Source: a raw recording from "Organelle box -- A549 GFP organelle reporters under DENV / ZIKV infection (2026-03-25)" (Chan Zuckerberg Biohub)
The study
Live A549 human lung adenocarcinoma cells, each well carrying one GFP-tagged organelle marker, were imaged in 3D every 6 h in two uninfected wells, one Dengue-virus well and one Zika-virus well. With this marker there are 18 uninfected, 9 Dengue and 9 Zika fields.

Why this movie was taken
It is one uninfected control field (well A1), for comparison with the infected wells; it was not chosen for what it shows and may be uneventful. Left panel: GFP-tagged NPM1, a nucleolus marker, as the archive's maximum projection, which may not span the cells' whole depth; it is reduced in size and shown with gamma 0.7 and fixed contrast, and the brightest parts can saturate. Right panel: label-free phase of the same field, one plane, reconstructed from brightfield. 0.353 µm per pixel. Only 4 frames, at 0, 6, 12 and 18 h after the first frame; cells can move, divide or detach unseen between them. No correction for bleaching, drift or focus was added. Fields of one well may overlap and are not independent replicates.

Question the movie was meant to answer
Without virus, do the NPM1 signal, the cells' shape and their number in the field change over 18 h, and if so how?

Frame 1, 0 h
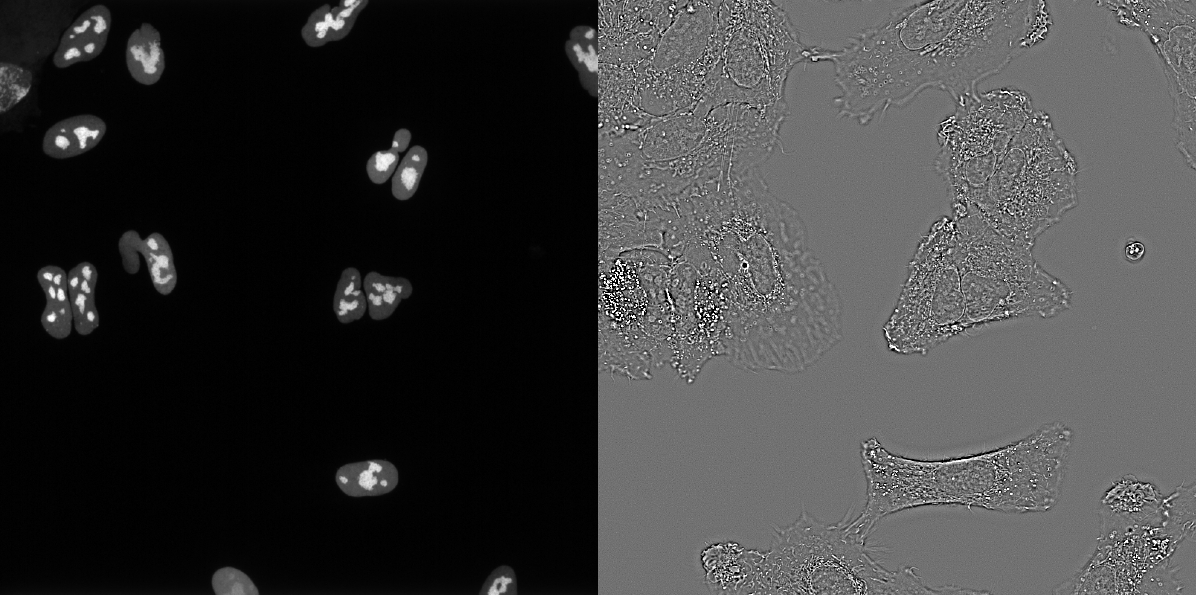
These A549 cells are making ribosomes. NPM1 concentrates in the outer, granular part of the nucleolus, where ribosomal subunits are assembled, and a smaller pool exchanges through the nucleoplasm. Nucleoli form as liquid-like condensates around active rRNA genes. In other work they disperse at mitosis, re-form and fuse in G1, and release NPM1 into the nucleoplasm when rRNA synthesis is stressed. With no virus added, this field sets the baseline for NPM1 distribution, cell shape and cell number.

Most of the roughly 16 nuclei, some cut by the field edge, are in interphase: NPM1 fills compact or branched nucleoli, typically about five times brighter than the nucleoplasm, with little in the cytoplasm. Several nuclei lie in close pairs. One pair is nearly mirror-image, with several separate nucleoli each, suggesting recent sisters or a binucleate cell. Its neighbour carries a hooked lobe without nucleoli, probably the irregular nuclear shape common in this aneuploid line. Two nuclei differ. At the upper-left edge, NPM1 is mottled through one nucleus with faint signal around it, perhaps entering or leaving mitosis, or stressed; one frame cannot decide. At the lower edge, a partly visible nucleus has a bright nucleoplasm and barely distinct nucleoli (about 1.5-fold), so weak nucleolar contrast already belongs to the uninfected baseline.

The cells are flat and adherent, with broad lamellae and granular cytoplasm around the nuclei. They cover about half the field, so they have room to spread, migrate and divide.

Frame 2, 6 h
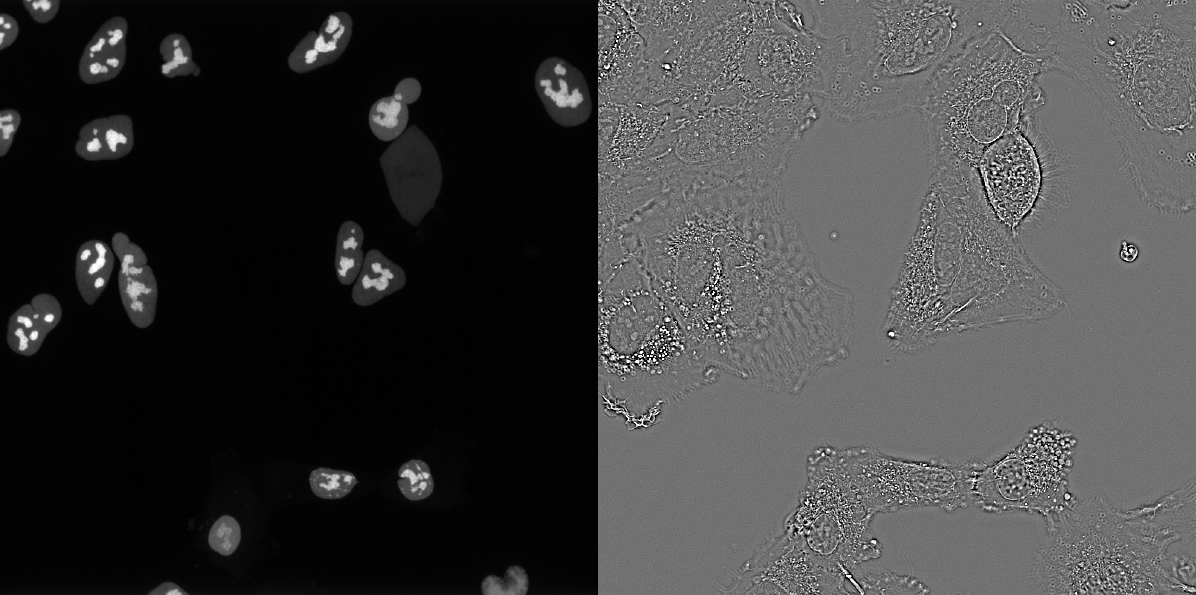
The cells are cycling, and one has entered mitosis. Beside the lobed nucleus, NPM1 has left its nucleolus and fills a dim, spindle-shaped cell body without a nuclear boundary, sparing a row of patches at its centre that are probably condensed chromosomes. Phase shows that cell compact and trailing fine retraction fibres. In other work, CDK1-cyclin B stops rRNA transcription at mitotic entry (PMC4449194) and phosphorylates NPM1 (PMC4032110) as the nucleolus dissolves; the drop in brightness probably reflects dilution.

Below, the lone bipolar cell has probably divided: two abutting cells occupy its place, each with re-formed nucleoli, and their nuclei measure about 137 µm² where the single one measured 225 µm². Faint NPM1 lingers in their cytoplasm, fitting recent exit from mitosis, although division itself went unseen. The mirror-image nuclei have probably moved apart, making separate cells likelier than one binucleate cell. The mottled nucleus at the upper-left edge can no longer be traced. Near the lower edge, one nucleus has weak nucleolar contrast and faint cytoplasmic NPM1. It may be the weak-contrast nucleus seen at that edge at 0 h, which would make a lasting cell state likelier than early G1; stress remains possible. A second weak-contrast nucleus is partly visible at the lower-right edge.

Elsewhere, nucleoli stay compact or branched. About 20 nuclei or mitotic cells are now visible, partly through movement across the edges.

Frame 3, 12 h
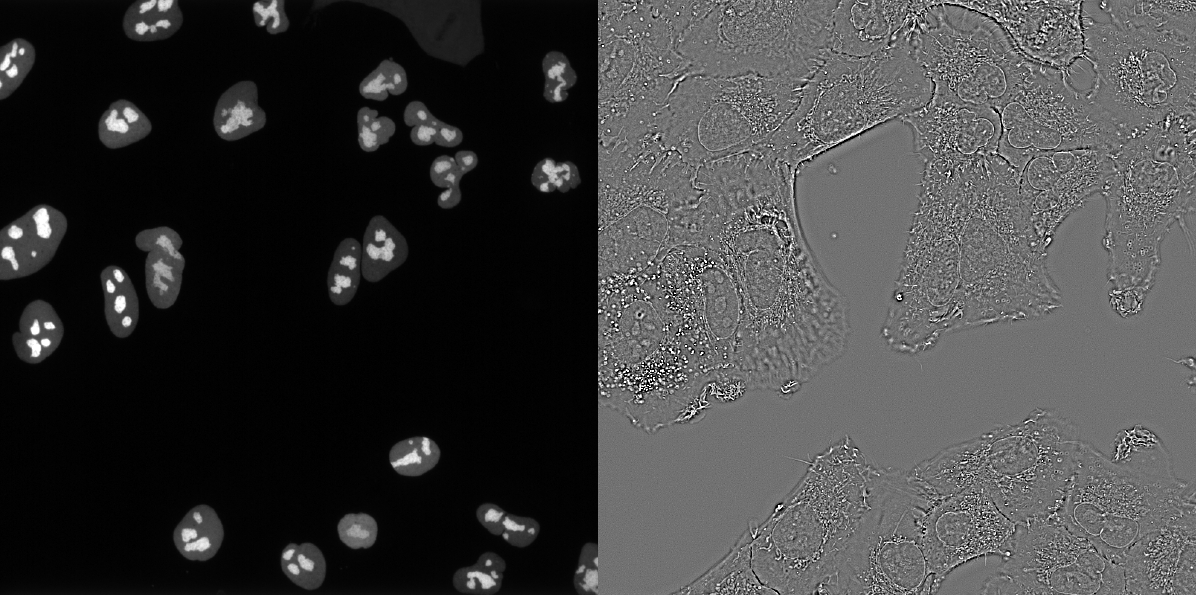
The population is still proliferating, with nucleoli dissolving and re-forming as cells cycle. The mitotic cell seen at 6 h is gone. Around its site, four small, irregularly lobed nuclei, each with compact NPM1 nucleoli, occupy about four spread cells. All four share a relatively bright nucleoplasm, as the lobed neighbour had, so completed division of both cells is likelier than immigration. On the right, two lobed nuclei of about 140 µm² replace one of 249 µm², probably sisters. At the upper edge another cell is in metaphase: NPM1 is dim and diffuse through its compact body but excluded from a straight bar about 12 µm long, the chromosome plate seen edge-on.

Between the lower cells, one small round nucleus has weak nucleolar contrast (about twofold, against fivefold typically). It cannot be securely matched to the similar nucleus at 6 h; if it is the same cell, this is a lasting state rather than early G1. Elsewhere, nucleoli remain well separated from nucleoplasm. What is probably the same folded nucleus on the left has dimmed: its nucleolar NPM1 is about 30% lower than at 0 h while its nucleus is larger and its summed signal is little changed, which suggests dilution or a looser nucleolus rather than loss of NPM1. A very large nucleus, over 420 µm² and cut by the left edge, has entered the field; it is probably polyploid.

About 25 nuclei or mitotic cells are visible, up from 20, partly through entry at the edges. Spread cells now abut more extensively, covering about 70% of the field.

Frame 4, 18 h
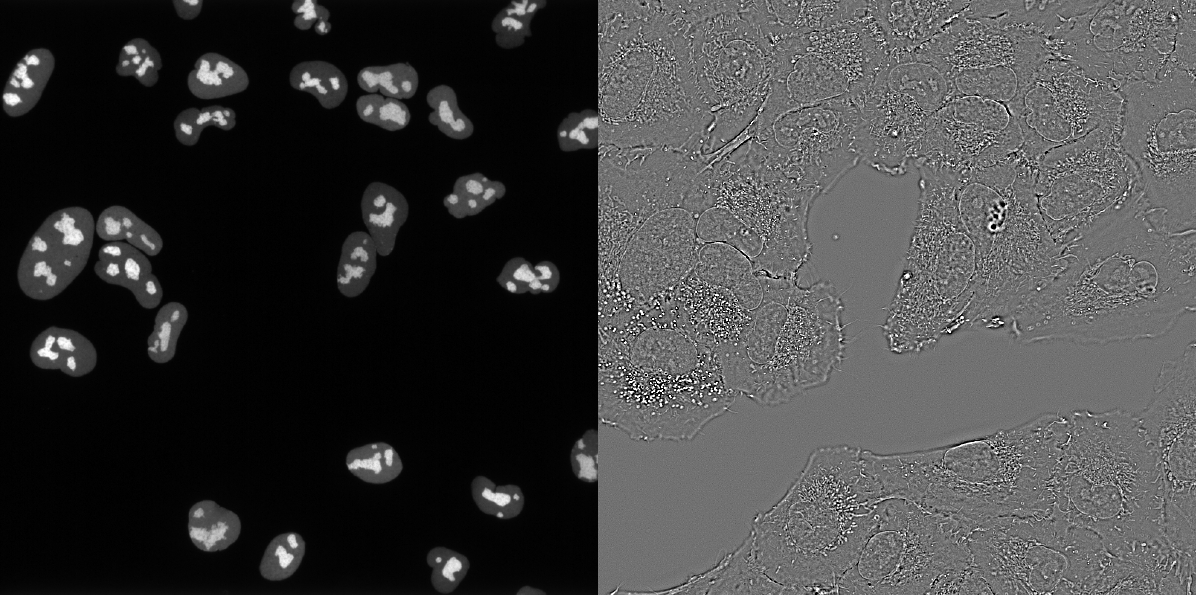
The cells keep proliferating, no mitotic cell is in view, and every nucleus well inside the field has interphase nucleoli. On the left, the folded, dim-NPM1 nucleus has been replaced by two smaller nuclei with similarly modest signal, on either side of the brighter neighbour with four nucleoli. Division is likely, with both daughters inheriting the lower NPM1-GFP level, though two overlapping nuclei at 12 h could also explain it. The very large nucleus beside them is now whole, at about 580 µm² against a typical 210 µm². In the upper-left group, two small nuclei of about 145 µm² with matching NPM1 levels have appeared, probably sisters, although which earlier nucleus divided is unclear.

The metaphase cell at the upper edge is gone. The four lobed nuclei just below it are probably still there: four nuclei keep their relatively bright nucleoplasm but now average about 190 µm², up from about 165, and the two most lobed have smoothed, which fits G1 growth. A fifth nucleus beside them has a dimmer nucleoplasm, so it came from elsewhere, perhaps from the metaphase cell.

One lower nucleus has patchy, weaker nucleolar NPM1, perhaps a cell-cycle or stress state. The small weak-contrast nucleus of 12 h is no longer recognisable.

About 28 nuclei are visible, up from 16 at the start. That is compatible with a doubling time near 24 h for A549 (PMC7781920), but entry across the edges contributes. The cells form more continuous sheets with broad lamellae, covering about four fifths of the field, while a cell-free gap persists. Without virus, NPM1 stays mainly nucleolar outside mitosis.

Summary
In these uninfected A549 cells, nucleoli assemble ribosomes around active rRNA genes. NPM1 concentrates in their outer, granular layer and exchanges with a nucleoplasmic pool. Nucleoli dissolve at mitosis and re-form in the daughters, so NPM1 also reports cell-cycle state.

At 0 h, about 16 nuclei were in view, nearly all with distinct nucleoli. At 6 h, one compact cell with retraction fibres held dim, diffuse NPM1 around NPM1-poor patches, as expected in mitosis, and two smaller nuclei had replaced the lone lower cell's single one. At 12 h, four small, lobed nuclei with nucleoli lay around the earlier mitotic site, while a second cell sat in metaphase at the upper edge, NPM1 excluded from its chromosome plate. By 18 h that cell was gone and the roughly 28 nuclei were in interphase. The completed divisions themselves fell between frames. Meanwhile, sparse cells with broad lamellae came to abut in more continuous sheets, leaving a cell-free gap.

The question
This movie answers it partly. Visible nuclei or mitotic cells rose from about 16 to 20, 25 and 28 across the four frames. Division contributed, but so did entry across the edges, so this is not a growth rate. The cells became more crowded and joined, covering about half of the field at 0 h and four fifths at 18 h, while most stayed flat and adherent; those that became compact were mainly mitotic or apparently just divided. NPM1 showed no population-wide redistribution: in nuclei clear of the edges, median nucleolar signal was about 5.1, 6.2, 4.9 and 5.5 times the nucleoplasmic signal across the frames, without a trend, and NPM1 became diffuse only in mitosis. One or two nuclei at 0, 6 and 12 h had a ratio of only 1.5 to 2.1. In a second uninfected well, nuclei like these appear to keep weak contrast for 18 h, so it need not mean infection or early G1. Few nucleolar signals reached the saturation limit, but a projection does not measure total NPM1. One field cannot represent the well.

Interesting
1. Some nuclei are lobed, with lobes lacking visible nucleoli (0 and 6 h), and the probable daughters at 12 h are strongly lobed. Chromosome missegregation could place rDNA-bearing chromosomes unevenly, or lobing could be a passing early-G1 shape. The most lobed of those daughters look smoother and rounder by 18 h, which favours the passing shape for them. Their identity is probable, the cause uncertain. Frequent imaging with a chromatin marker, then rDNA FISH, would test this.

2. One central pair of nuclei stays together throughout. In the right-hand one, about four nucleolar masses at 0 h appear as one C-shaped mass at 6 h, which suggests condensate fusion; in other human cells, fusing nucleoli take hours to round up (PMC6879204). Confidence is moderate at best, because the mass looks divided again at 18 h and projection can merge separate nucleoli. Imaging in 3D every few minutes would show fusion.

3. The two cells of the left-hand, mirror-image pair both seem to keep dense perinuclear granules in phase after they separate, while their neighbours have fewer. If they are sisters, they may have shared a granule-rich cytoplasm at division. The granules could be lipid droplets or lamellar bodies, given A549's alveolar type II-like character. Their identity is a guess and the cells' continuity is only probable; lipid dyes and ABCA3 staining would distinguish them.

